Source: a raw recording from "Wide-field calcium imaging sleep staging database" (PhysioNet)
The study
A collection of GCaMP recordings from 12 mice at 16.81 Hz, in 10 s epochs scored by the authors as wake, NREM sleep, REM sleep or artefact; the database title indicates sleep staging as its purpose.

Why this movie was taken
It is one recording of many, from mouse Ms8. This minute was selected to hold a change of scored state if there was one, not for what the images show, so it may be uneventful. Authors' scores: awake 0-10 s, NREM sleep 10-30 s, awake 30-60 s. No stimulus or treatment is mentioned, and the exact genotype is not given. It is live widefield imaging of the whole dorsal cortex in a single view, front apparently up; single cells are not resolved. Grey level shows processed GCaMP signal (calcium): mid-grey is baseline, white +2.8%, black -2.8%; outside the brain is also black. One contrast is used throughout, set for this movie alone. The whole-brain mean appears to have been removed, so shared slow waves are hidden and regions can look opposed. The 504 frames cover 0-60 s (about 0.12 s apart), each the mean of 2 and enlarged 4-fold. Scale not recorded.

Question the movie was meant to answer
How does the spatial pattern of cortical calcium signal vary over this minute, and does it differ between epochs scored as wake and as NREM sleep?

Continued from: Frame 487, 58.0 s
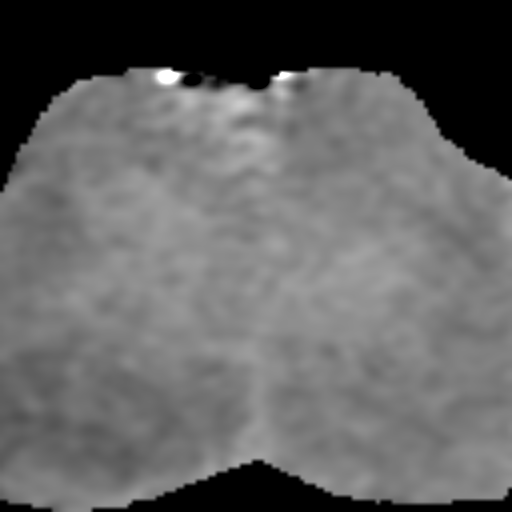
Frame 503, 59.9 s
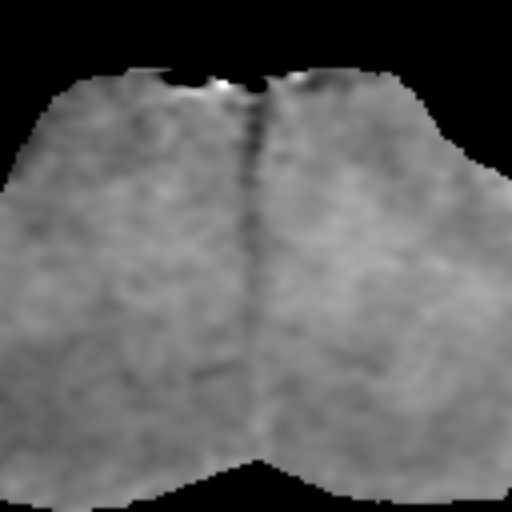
Central cortex on both sides stays relatively active to the end of scored wake, and the activity extends forward. The right somatosensory patch leads at 58.3 s. By 59.5-59.6 s mirrored patches reach into neighbouring motor cortex, with a right-sided band running toward lateral cortex; by 59.9 s the motor part has weakened while the right central patch remains about 0.6% above the mean. This would fit coordinated limb sensory and motor processing, though no behaviour is recorded. Posterior cortex is low on both sides from about 58.4 s, deepest on the left, and mean removal may deepen it.

The sagittal sinus is bright at 58.6 s, then flickers between bright and dark frontally from 59.0 s while its rear end stays near or slightly above the mean. That uneven change favours blood or movement over a uniform hidden calcium rise.

Across the minute, paired regional shifts occurred in both scored states, so none is unique to NREM. The strongest motor-low, posterior-high pulses, however, came in scored NREM (10.7-12.2, 21.5, 29.0 s) and within half a second after it (30.4 s), with one weaker example well into wake (54.6 s). Abrupt movement of the brain's edges occurred only in scored wake. One short sleep episode cannot show that these differences are general, and shared slow waves would remain hidden.

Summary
The dorsal cortex works as linked regional networks: thalamic input and callosal fibres tend to recruit matching areas of both hemispheres together, and GCaMP reports their pooled calcium. Against the subtracted brain-wide mean, activity moved repeatedly among motor, somatosensory and posterior cortex.

In scored wake the mouse probably moved twice (4.7-5.1 and 7.9-8.7 s): the brain's edges and a line like the coronal suture jumped, with motor cortex low at 4.8-5.6 s. It then stayed still until 40.0 s. In scored NREM, posterior cortex pulsed against motor cortex (10.7-12.2 s), central cortex was recruited twice (15.4 and 17-18.5 s), and the motor-low, posterior-high pattern returned (21.5, 29.0 s), with one more at 30.4 s, just into scored wake. A right-sided motor dip then lingered to 34.8 s. Movement from 40.0 to 42.2 s came with a central and parietal rise. Motor and central cortex then stayed raised with visual cortex low until about 48 s, and a weaker posterior pulse train followed (54.0-54.6 s). Central activity reached motor cortex at the end.

Most shifts were roughly mirrored, fitting shared drive. Movement and blood also shaped the signal.

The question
The movie answers this partly. The spatial pattern varies within a fraction of a second, through paired regional pulses, front-back reversals and nearly even periods. No pattern is exclusive to a state: central patches occur in both (15.4, 47.7 s), and the motor-low, posterior-high pattern occurs in scored wake at 54.6 s. There is a difference in degree. Visual cortex exceeded motor cortex by more than 0.8% for about 11% of scored NREM, 0% of 0-10 and 40-50 s, and about 5% of 30-40 and 50-60 s, the 30-40 s share coming from the event at 30.4 s. Abrupt edge movement occurred only in scored wake, as expected since NREM mice lack body movement (PMC7758068). The clearest visible transition is at 40.0 s, with movement, not at 30 s; the still stretch from 30 to 40 s may include drowsiness. One 20 s NREM block cannot establish a state effect. Recordings from other mice warn against generalising: in one, front-back swings were as large in scored wake as in NREM. Mean removal also hides shared slow waves.

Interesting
Left posterior cortex was lower than right almost continuously from 2 to 40 s, in both states, by about 0.3%. The offset nearly vanished when the mouse moved at 40 s and partly returned later. I am sure of the asymmetry; the timing makes an optical or vascular cause at least as likely as unequal visual drive. Other sessions with haemoglobin reflectance, motion tracking and bilateral electrodes would test it.

The sleep-like motor-low, posterior-high event at 30.4 s, and the right motor dip that outlasted it, fell in scored wake while the animal was still. This could be local sleep persisting past the scored boundary, or quiet-wake slow activity; confidence is low. Finer scoring from EEG and EMG, with local unit recordings, would decide.

The frontal sagittal sinus brightened about 2 s after posterior-over-motor activity, across the whole minute (correlation 0.70), as at 11.9 then 13.6 s. That delay suits a blood response to neuronal activity. But the relation was absent or weak in three other recordings, two from this mouse, so confidence is moderate at best. Unsubtracted calcium, simultaneous haemoglobin imaging and GFP control mice could test it.

